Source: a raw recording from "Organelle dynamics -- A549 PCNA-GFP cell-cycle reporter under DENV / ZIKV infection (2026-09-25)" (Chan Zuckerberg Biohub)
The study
Live A549 human lung adenocarcinoma cells with endogenously tagged PCNA-GFP, a cell-cycle reporter that marks DNA replication foci in S phase, were left uninfected or given Dengue or Zika virus at MOI 5 (70,000 cells seeded per well). They were imaged in 3D on a combined label-free and light-sheet microscope, 33 fields per condition. The collection was made to follow organelle and cell-cycle dynamics during infection.

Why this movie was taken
It is one of the 33 Zika fields and was not chosen for what it shows; it may be uneventful. Left panel: PCNA-GFP fluorescence (white), a projection that may not span the cells' whole depth, shown with gamma 0.55 and fixed contrast; the brightest parts can saturate. Right panel: label-free phase of the same field, one plane. No channel reports which cells are infected. 91 frames, 30 min apart, from 3 h to 48 h after infection; 0.227 µm per pixel. Bleaching, drift and focus are uncorrected. Fields of one well can overlap, so they are not independent replicates. Uninfected (C2) and Dengue (C3) movies share this layout.

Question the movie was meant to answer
What happens, if anything, to PCNA signal, cell division, and cell shape and number over this period in a Zika-exposed well?

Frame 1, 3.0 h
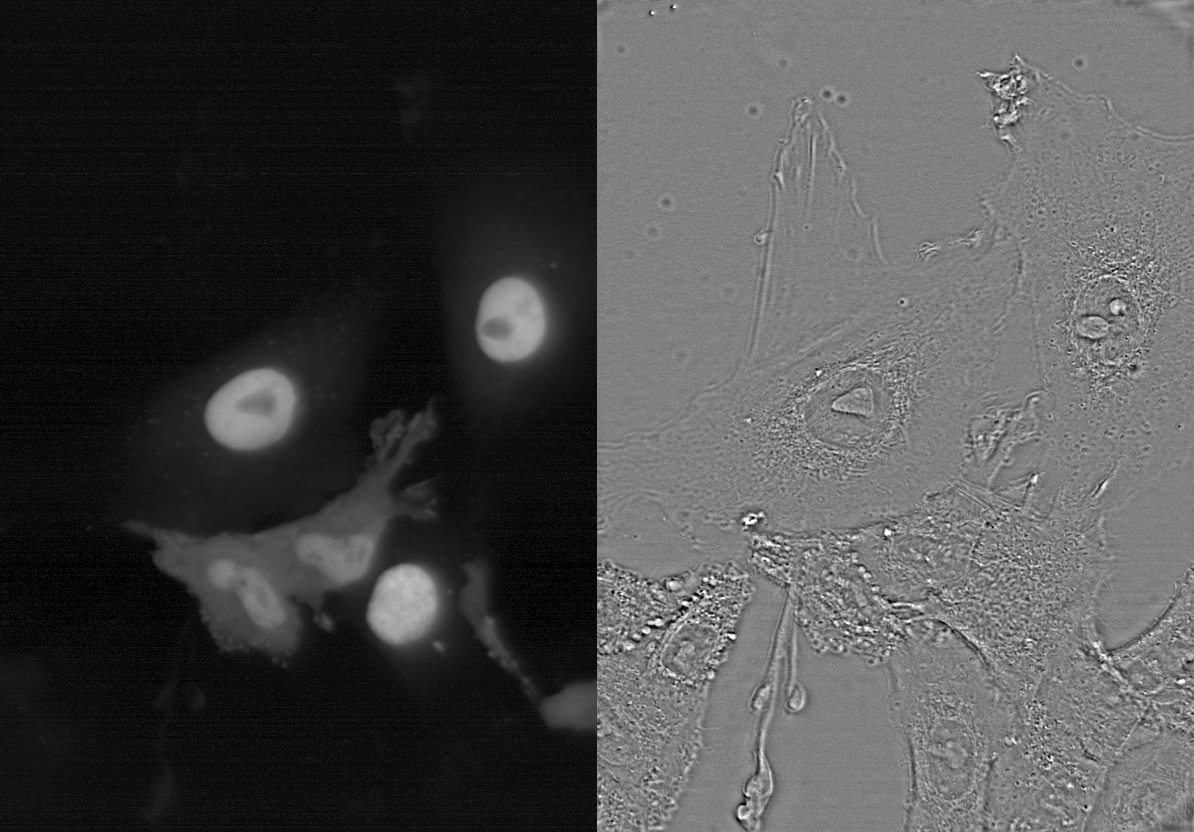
These are A549 lung adenocarcinoma cells, in which PCNA, the sliding clamp that holds DNA polymerase on its template, carries GFP. PCNA is spread through the nucleus in G1 and G2, gathers at replication sites in S phase, and disperses through the cell when the nuclear envelope breaks down at mitosis. Zika is known to enter by endocytosis and copy its RNA on remodelled ER membranes. At 3 h most infected cells would probably be at entry or first translation, so this is close to a baseline. The experiment asks whether cycling, shape and survival then change, though nothing here marks infected cells.

Two broadly spread cells hold smooth nuclear PCNA excluded from large nucleoli, which phase also resolves amid granular perinuclear organelles; they are not in obvious S phase, and G1 and G2 cannot be separated. A third nucleus is brighter, finely mottled and shows no nucleolar gap; it could be replicating, but lost nucleoli fit condensing chromatin in late G2 or prophase better. Two adjoining cells keep much PCNA in the cytoplasm around dimmer, lobed nuclei; they could be recent daughters still reimporting it, or cells with abnormal PCNA distribution or stress. Several cells visible in phase show almost no PCNA, perhaps through low expression or a missing tag. No cell is rounded for mitosis.

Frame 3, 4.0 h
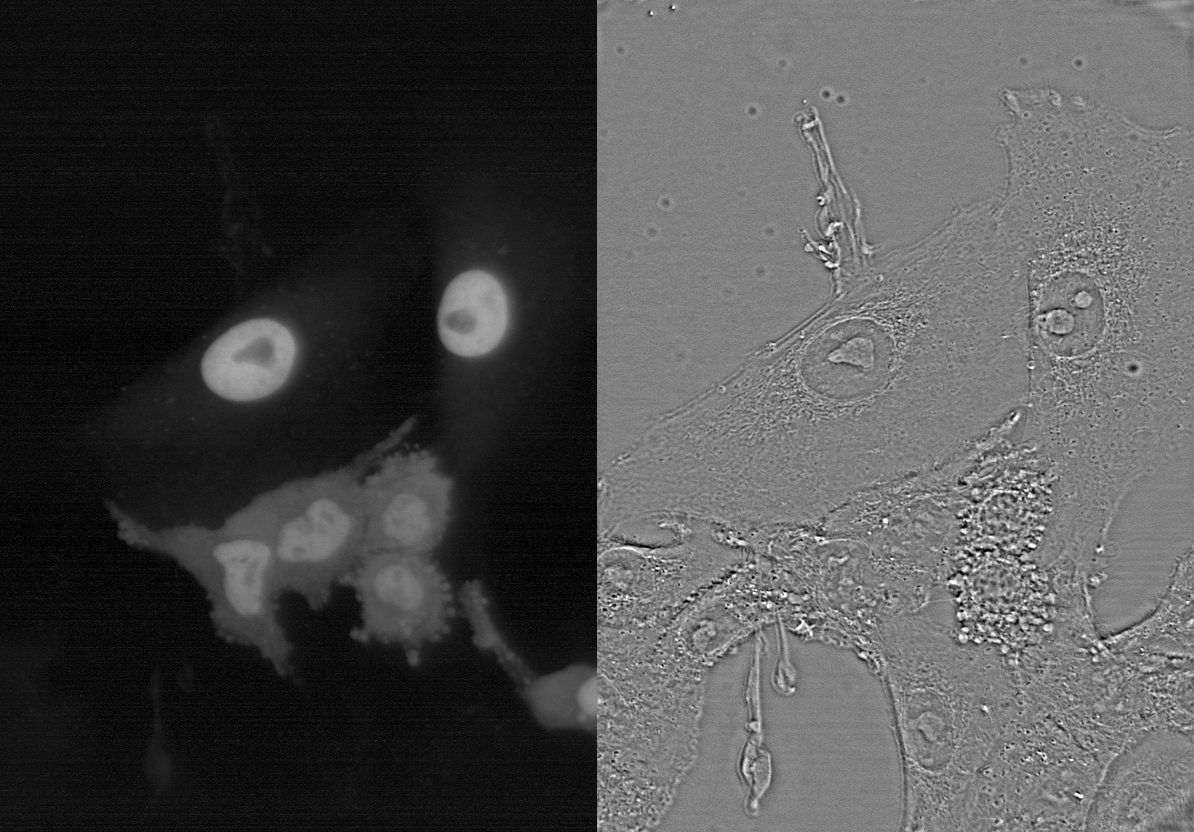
The brightest cell has divided. Its mottled nucleus at 3.0 h gave way by 3.5 h to two rounded cells with PCNA spread throughout, as expected once the nuclear envelope has broken down; going from an intact nucleus to two cells within 30 min means it was already in late G2 or prophase at 3.0 h. By 4.0 h each daughter has a dim, PCNA-enriched nucleus, so envelopes have reformed and import has begun. The daughters' many surface blebs fit the cortical blebbing known as cells exit mitosis and respread; apoptosis is less likely while nuclei are reforming.

The adjoining pair now shows stronger nuclear contrast, and the new daughters resemble them, which supports recent division over stress. The upper spread cell withdrew its broad protrusion, leaving a thin, beaded remnant, while its nuclear PCNA stayed smooth.

Division therefore continues in this well at 4 h, although the infection status of these cells is unknown.

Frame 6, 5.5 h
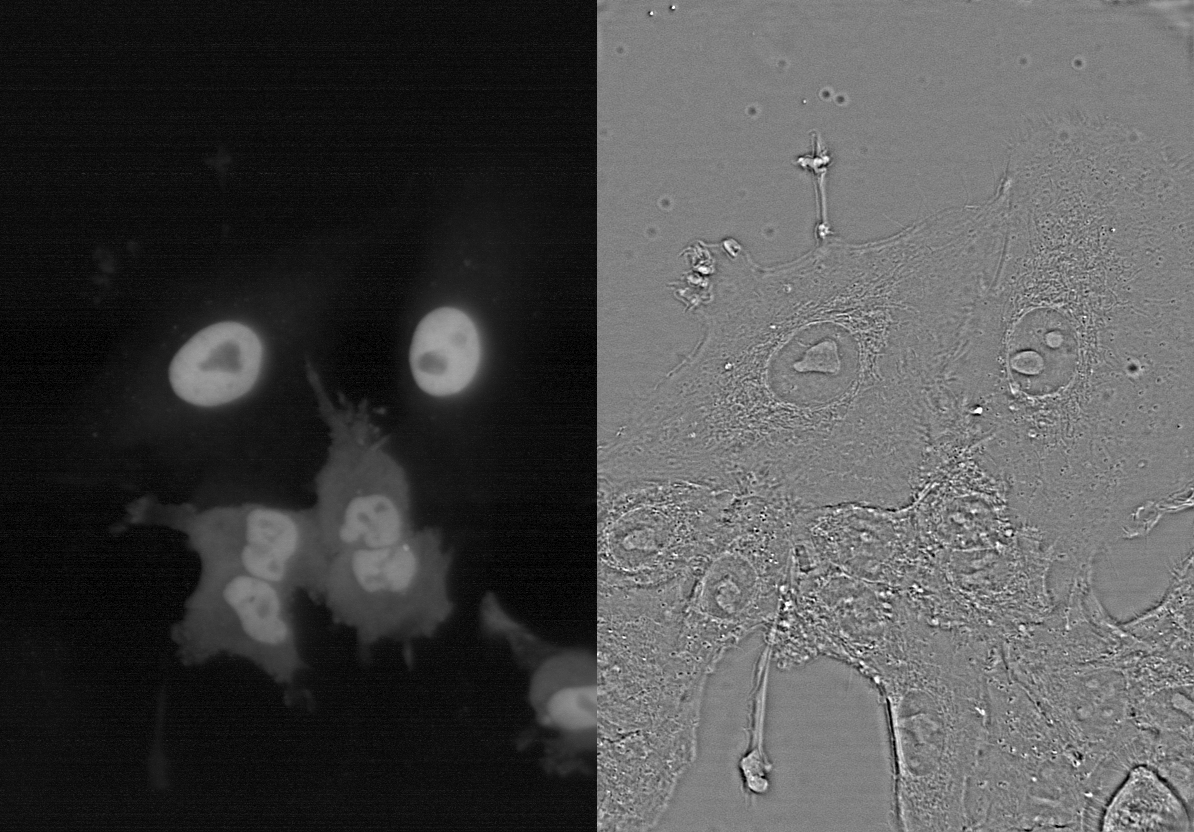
The two new daughters have moved from mitotic exit into early interphase. By 4.5 h most of their blebs had subsided, and by 5.5 h they had flattened and extended protrusions, as expected when cortical tension falls and adhesions rebuild. PCNA now outlines lobed nuclei with dark gaps, probably reassembling nucleoli. Their survival and respreading argue further against apoptosis. The nuclei now lie almost touching and I cannot resolve a membrane between them, so complete abscission is unconfirmed; the same is true of the neighbouring pair, whose nuclei have also drawn together.

That neighbouring pair still holds much cytoplasmic PCNA, so a short import delay after division, which I favoured, explains it less well; slow G1 import or unusual PCNA handling remains possible.

The upper spread cell pulled in its left edge, leaving crumpled remnants, while both spread cells' nuclei shifted the same way, indicating migration. Their smooth PCNA still shows no replication foci. Nothing here points specifically to Zika.

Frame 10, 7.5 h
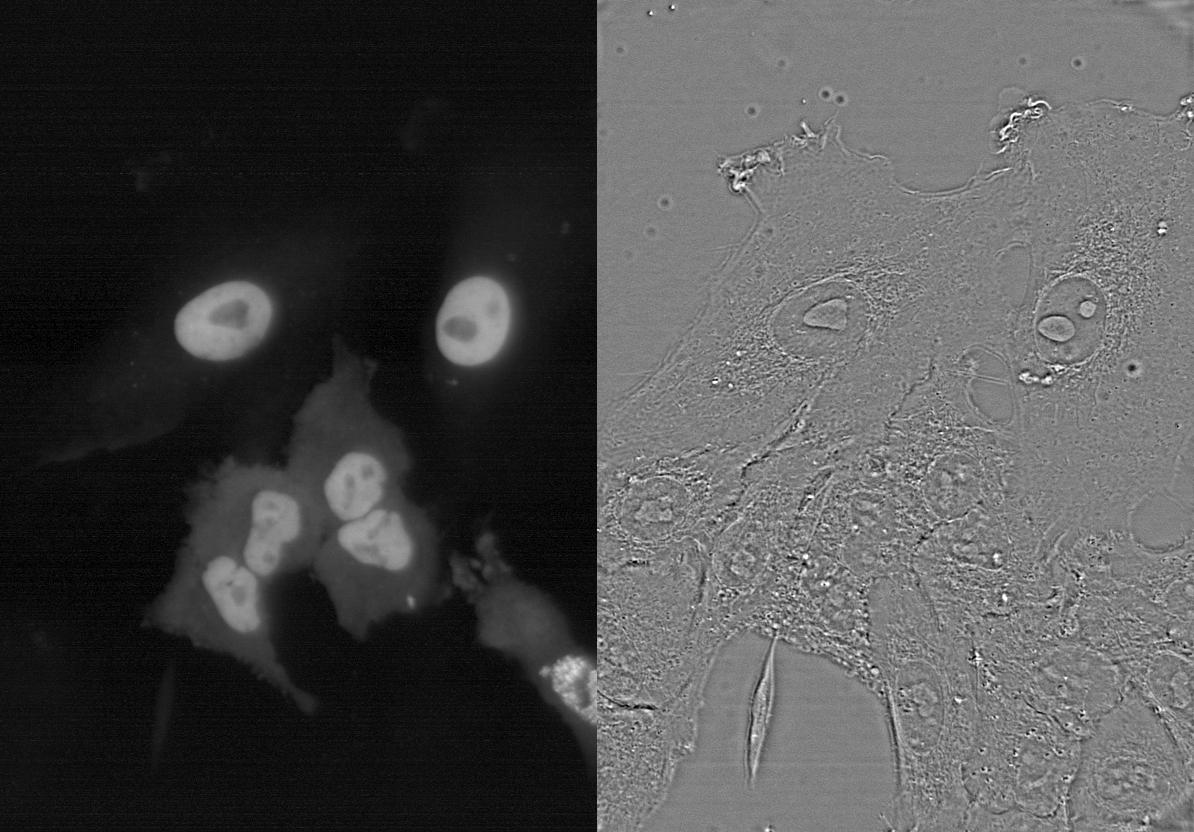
A cell entering at the lower right is now in S phase. Its nucleus, mostly in view at 5.0 h, was smooth around a clear nucleolus and was still smooth at 6.0 h; from 6.5 h many bright PCNA foci fill the part in view, marking sites where clamps have loaded for DNA replication. S phase therefore began between 6.0 and 6.5 h. Coarse, clustered foci would suggest mid or late S in many lines, but uninfected cells from this experiment also show coarse, bright foci within half an hour of S entry. Nothing reports whether this cell is infected.

The new daughters continue into interphase: their nuclei have grown smoother and more clearly bounded, with more distinct nucleolar gaps. They stay pressed together within cytoplasm where no dividing membrane is resolved, so binucleation remains possible. Both they and the neighbouring pair retain cytoplasmic PCNA 3.5 h after envelope reformation; uninfected daughters do the same for hours, so slow import or high cytoplasmic PCNA after division is likelier than stress.

The two large spread cells pushed ruffled margins into free space, with gaps opening between them, while their nuclei stayed free of foci.

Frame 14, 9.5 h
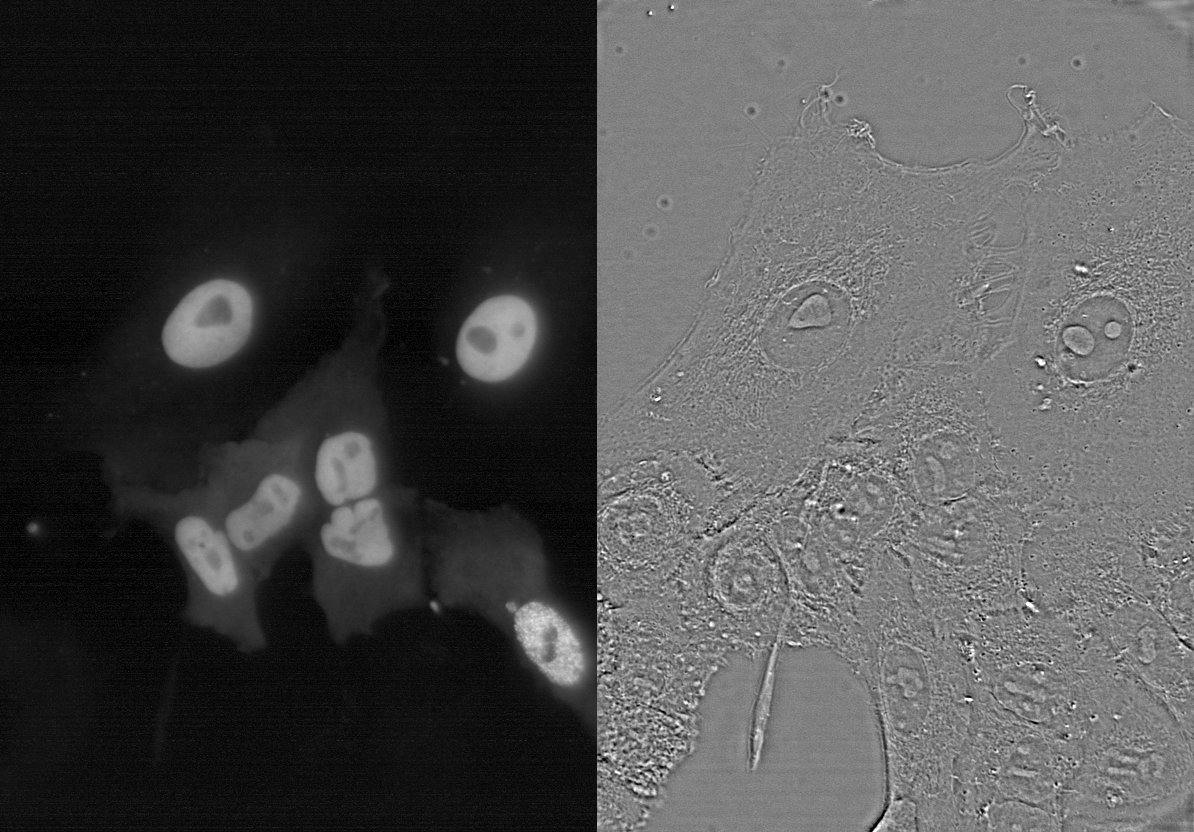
The S-phase cell is still replicating its DNA while it crawls in among its neighbours. Its nucleus, now wholly in view, is filled with small PCNA foci around dark nucleoli, as expected in the first hours of S phase. A small PCNA-positive body beside this nucleus, present since 6.5 h, could be a nuclear bleb or micronucleus. The cell's ragged front smoothed into a broad lamella by 9.0 h and met the neighbouring paired cells along a straight boundary by 9.5 h, fitting contact.

Those two pairs remain in interphase without foci. The pair farther from the S-phase cell has smoother, better separated nuclei; in the nearer pair, one nucleus became deeply cleft. Their cytoplasmic PCNA looks somewhat dimmer, possibly through thinning as they spread.

PCNA-poor cells rounded at the field edge: a blebbed one at 8.5 h, then a smooth one held on retraction fibres at 9.0 h. By 9.5 h only flat, rough-surfaced cells lay there, which fits mitosis and respreading better than death, though no daughters are resolved. The large spread cells keep remodelling their margins, with no Zika-specific change evident.

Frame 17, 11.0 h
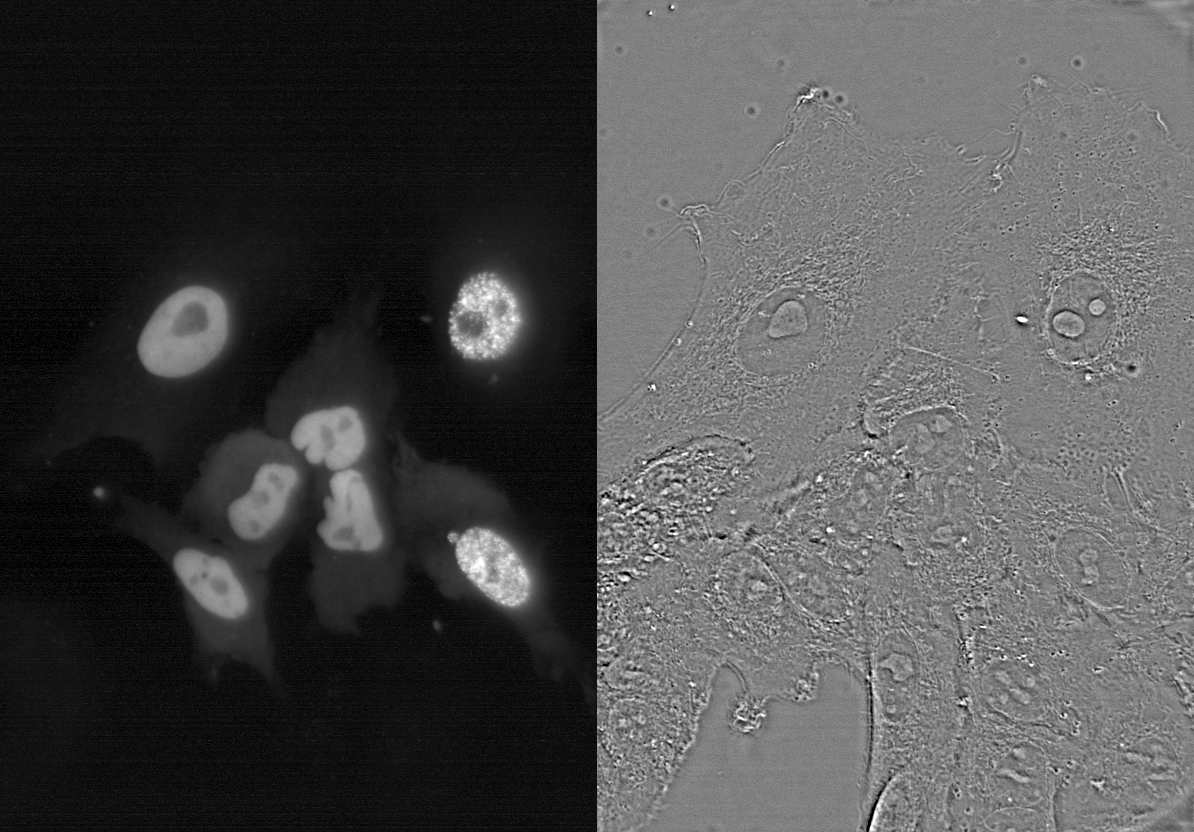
The large spread cell beside the upper one has entered S phase. Its nuclear PCNA was smooth at 9.5 h and faintly textured at 10.0 h; by 10.5 h many bright foci filled the nucleus outside its nucleoli, and they persist. The diffuse PCNA between them dimmed, as expected when clamps load onto chromatin at replication sites. Repair can also recruit PCNA, but this abrupt, nucleus-wide pattern fits S entry better. I could not separate G1 from G2 before; this cell was probably in G1. The upper spread cell remains without foci.

The earlier S-phase cell is still replicating 4.5 h after its foci appeared, and the small PCNA-positive body moves with its nucleus, supporting a bleb or micronucleus.

The pair farther from it drew apart into cells with separate cytoplasm, which argues against binucleation there. A PCNA-poor neighbour rounded with a metaphase-like plate at 10.0 h and was respreading by 11.0 h, probably after dividing. Cycling continues, with infection status unknown.

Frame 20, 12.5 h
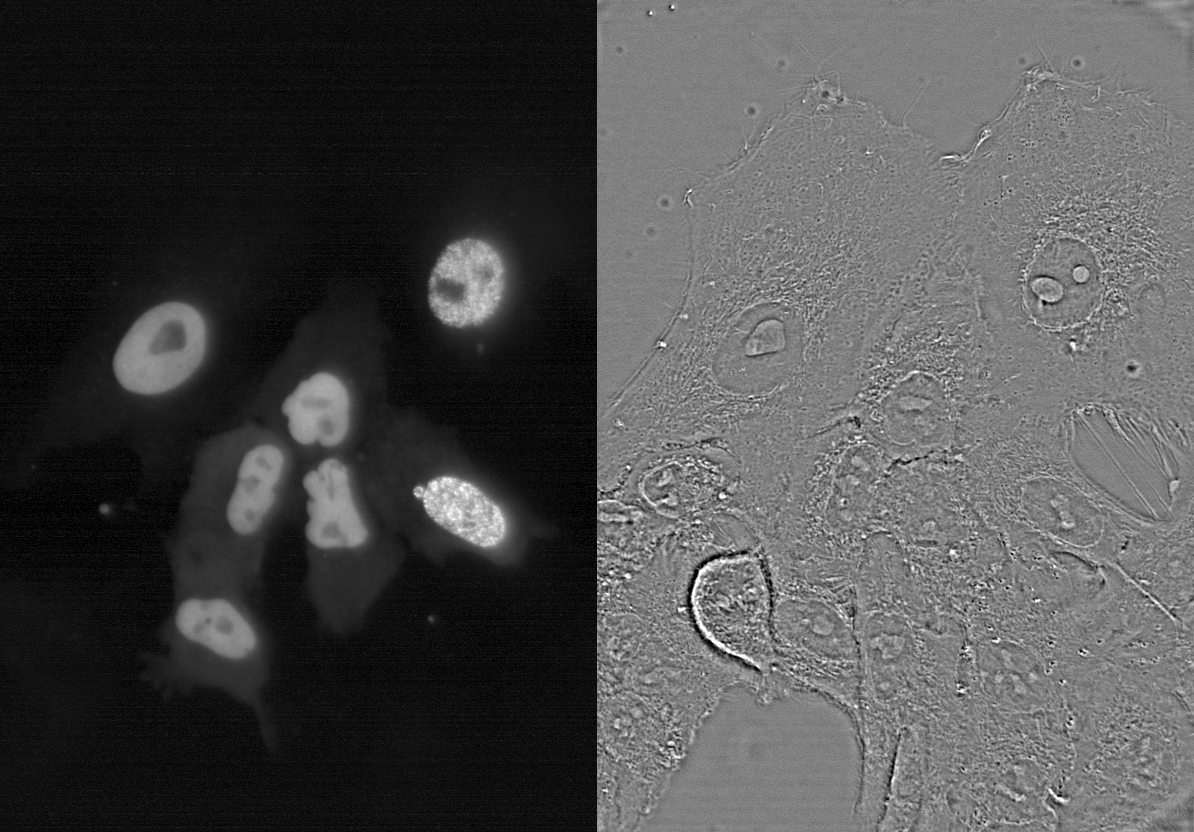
Two cells continue copying their DNA. In the large spread cell that recently entered S phase, PCNA foci become finer and more evenly packed outside the nucleoli, probably as more replication sites activate, though focus could contribute. The earlier S-phase cell retains foci 6 h after I first saw them. Its attached small body now shows PCNA-bright spots, suggesting it contains replicating DNA; bleb and micronucleus remain unresolved.

A PCNA-poor neighbour, flat at 12.0 h, rounded abruptly by 12.5 h. Mitotic entry fits best, but no metaphase plate is clear and early death remains possible.

The nuclei of the pair nearer the S-phase cell separate, with a boundary between them in phase, favouring two cells over binucleation. Both pairs still lack foci, consistent with G1.

Beside the earlier S-phase cell, a gap opened from 12.0 h, crossed by straight retraction fibres where moving cells left adhesions behind. Its tail shortened too. This fits migration, with nothing Zika-specific.

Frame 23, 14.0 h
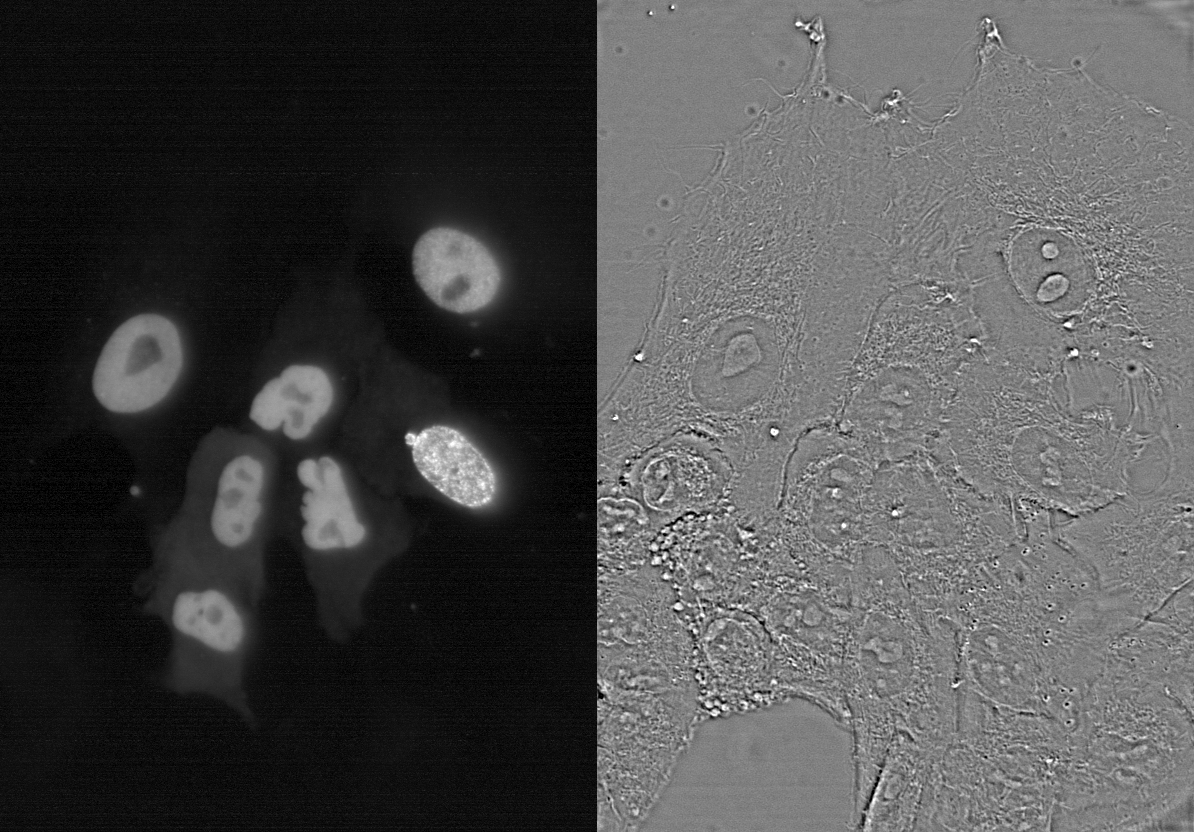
The PCNA-poor cell that rounded at 12.5 h was in mitosis, not dying: by 13.0 h it had become two rounded cells, and by 13.5 h both had flattened with visible nuclei. By 14.0 h small refractile blebs crowd the daughters' margins. Cortical blebbing during respreading fits, as in the earlier division, but it peaks after flattening here, so stress cannot be excluded.

In the large spread cell, PCNA foci have lost contrast steadily since 10.5 h and were nearly gone by 13.5 h, leaving a fine grain as diffuse nuclear signal returned, only about 3 h after they appeared. The neighbouring S-phase nucleus stays sharp, so a focus shift is an unlikely explanation. In uninfected cells of this line, foci last about 15 h or more and stay bright throughout. Replication has probably stalled or been aborted soon after entry, or the foci marked a transient repair response. Its nucleus also rotated, carrying its nucleoli around.

The earlier S-phase cell is still replicating 7.5 h on, with foci now more prominent along the nuclear edge, suggesting mid S. The pairs remain without foci.

Cells largely recovered the nearby gap, while the large cells' upper edges withdrew locally, leaving tethered spikes. Division and replication continue, with nothing Zika-specific.

